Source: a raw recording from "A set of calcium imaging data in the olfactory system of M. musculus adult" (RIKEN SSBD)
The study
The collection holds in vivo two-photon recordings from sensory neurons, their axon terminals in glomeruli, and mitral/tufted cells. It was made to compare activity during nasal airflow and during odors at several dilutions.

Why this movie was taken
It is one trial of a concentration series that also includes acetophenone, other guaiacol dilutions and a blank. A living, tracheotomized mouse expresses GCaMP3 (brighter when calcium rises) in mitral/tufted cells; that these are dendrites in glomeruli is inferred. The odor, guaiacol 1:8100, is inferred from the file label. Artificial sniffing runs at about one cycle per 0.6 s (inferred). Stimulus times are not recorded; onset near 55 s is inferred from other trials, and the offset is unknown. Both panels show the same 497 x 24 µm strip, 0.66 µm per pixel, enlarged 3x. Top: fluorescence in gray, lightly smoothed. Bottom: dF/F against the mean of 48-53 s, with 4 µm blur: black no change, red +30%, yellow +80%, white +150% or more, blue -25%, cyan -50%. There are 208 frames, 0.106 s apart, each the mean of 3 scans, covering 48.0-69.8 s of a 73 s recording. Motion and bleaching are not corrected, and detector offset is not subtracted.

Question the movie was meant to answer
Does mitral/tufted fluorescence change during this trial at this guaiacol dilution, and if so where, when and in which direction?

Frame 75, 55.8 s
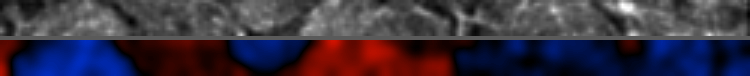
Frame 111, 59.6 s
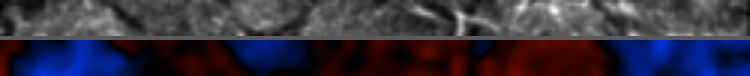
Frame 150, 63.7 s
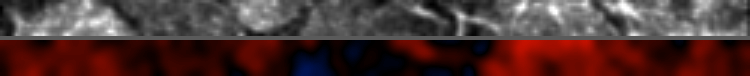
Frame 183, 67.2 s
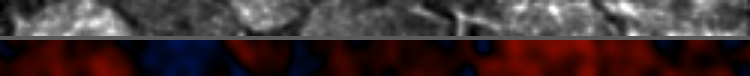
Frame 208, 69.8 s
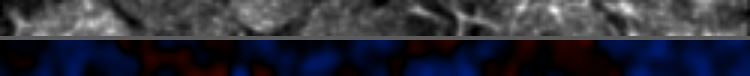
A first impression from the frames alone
Output cells go from suppressed to excited, and the excitation grows rather than ends when suppression lifts elsewhere. In the frames this glomerulus is below baseline at 55.4-56.6 s, turns positive by 59.2-59.6 s, and looks at least as raised at 62.3-66.0 s, after the bright and round glomeruli have recovered, as at 60.4-61.1 s. A simple odor response should fall at offset. My inference is that two inputs add: a shared suppression linked to the airstream switch (present in the blank, per the notes) and a slower guaiacol excitation. The excitation would be partly masked until the suppression stops. Slow odor clearance, persistent dendritic depolarization or a slow focus change are alternatives.

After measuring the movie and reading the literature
One weak-smell trial: dimming, brightening, then slow fading
In a single recording from one mouse, one smell-relay unit first dimmed and then brightened during a very weak smell; it stopped growing before the smell's inferred end and faded over seconds, which resembles slow responses already described and whose cause is untested.

A glomerulus is where sensory axons meet the dendrites of output cells, so its GCaMP signal (here inferred to be mitral/tufted) reports how strongly one odor channel is passed on. The first reader saw one glomerulus go from suppressed to excited during very dilute guaiacol, with excitation growing after suppression lifted elsewhere. This is one glomerulus of six regions measured, in one trial; the decisive tests (repeats, valve times, sensory terminals) are unavailable.

The first half holds. The signal falls to -14%, crosses zero near 57 s and reaches +24% at 59-60 s, against a per-sniff scatter of 2.4%. It does not depend on region choice. Planted shifts and blur are detected by the tests used, and the glomerulus shows at most 0.11 pixel of shift and no blur.

The second half needs correction. Excitation peaks before the inferred offset, sags, bumps briefly at 62 s, then declines by 2.2% per second. After subtracting the blank it shrinks steadily from +32% to +18% to +7%. The raw trace appears not to end because, in the blank too, this glomerulus is about 9% low until offset and then recovers. Two adding inputs are therefore compatible with the data, but not tested: the estimated offset step (+8%) is no larger than the estimator's own null (SD 6.5%).

Several measurements go against a simple sum. The right-hand region brightens in the blank and dims with odor, so suppression is not uniformly shared. The early dip is nominally deeper than the blank's, leaving room for odor-evoked inhibition. Late levels at 63-65 s are +17, +4, +19 and -26% for guaiacol 1:8100, 1:2700, 1:100 and acetophenone, so a tail is not a consistent property. Another region drifts by +11 to +19% late in three trials, so the part after 65 s may be spontaneous.

Dip then excitation appears in 2 of 4 other movies, and onset is earlier with stronger guaiacol. Frame averaging cannot create changes lasting seconds, but the short excerpt and fixed baseline could contribute to the late offset.

The probable source paper could not be read. The nearest opened paper already describes slow rises, slow returns after offset and biphasic glutamate signals on mouse M/T dendrites (PMC8059884); others report concentration-dependent sign change (PMC11908152) and M/T activity after offset (PMC13066794). What remains is a single new instance of known behaviour.

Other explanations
Probabilities are alternatives to the 50% above.
(1) Odor-evoked suppression (lateral inhibition or reduced input) followed by slow recruitment, about 25%. For: nominally deeper dip than blank; right-hand region suppressed only with odor; acetophenone also dips before excitation. Against: most of the dip is in the blank.
(2) Odor response during the stimulus, but the late elevation mostly spontaneous or slow baseline change, about 15%. For: late +11 to +19% excursions in another region and in other trials; +9% remains at the end; single trial. Against: the 62-65 s level is continuous with the odor-period rise, and blank excursions in this glomerulus stay within about 3% after 62 s.
(3) Post-inhibitory rebound, about 5%. For: right-hand region overshoots by +12% at 61.8-63 s. Against: already excited before offset; blank gives only +2-4%.
(4) Focus or motion, about 5%. For: no structural marker; depth shift without blur possible. Against: gradient shift at most 0.11 px, planted-blur control, neighbours differ.
Slow odor clearance is one possible cause of the tail inside the best explanation. Against it: at 1:2700, with three times more odor, the signal is at +10% by 62 s and at zero by 65 s.

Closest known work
Nearest, opened: PMC8059884. Glutamate input to M/T dendrites in mouse glomeruli includes slow 'facilitating' rises, 'prolonged increases that returned slowly to baseline after odorant offset', and biphasic responses (3.5% of pairs); higher concentration recruits slowly increasing responses in weakly responsive glomeruli. Same: these time-course classes in single glomeruli. Different: mainly a glutamate sensor. Left as new: only this odor, this glomerulus, and a blank trial showing stimulus-period suppression without odor.
PMC11908152 (opened): M/T glomeruli suppressed at lower and excited at higher concentration (DI, 10% of classified). Different: across concentrations, not sequentially within a trial.
PMC13066794 (opened): M/T glomerular activity for seconds after offset, with anticorrelated OFF patterns, possibly by release of inhibition. Different: OFF ensembles largely distinct from ON; here the glomerulus is already ON.
PMC3578271 (opened): OFF responses in juxtaglomerular neurons; different cell class.
PMC3761593 (Patterson 2013, odor afterimage): tried, not in the open collection; known only from reference lists.
PMC7335155 (passages only): used only to identify the likely source.

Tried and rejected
Rejected: growth through offset (slope not significant, then negative). Rejected as main cause: saturation, duplicated frames, in-plane motion and blur (planted controls), ROI choice. Averaging: each frame is the mean of 3 scans and windows average whole sniffs; this can smooth a step over about 0.6 s but cannot create a rise of several seconds. The dF/F display divides by 48-53 s, so a drifting baseline could create part of the late offset. The excerpt starts at 48 s and stops at 69.8 s, so earlier baseline drift and the full return cannot be seen. Detector offset is not subtracted, which affects size but not sign. Cubic-fit standard errors in a check were too optimistic; the empirical null replaces them. Sniff-phase fit was not decisive. A further dilution was not available.

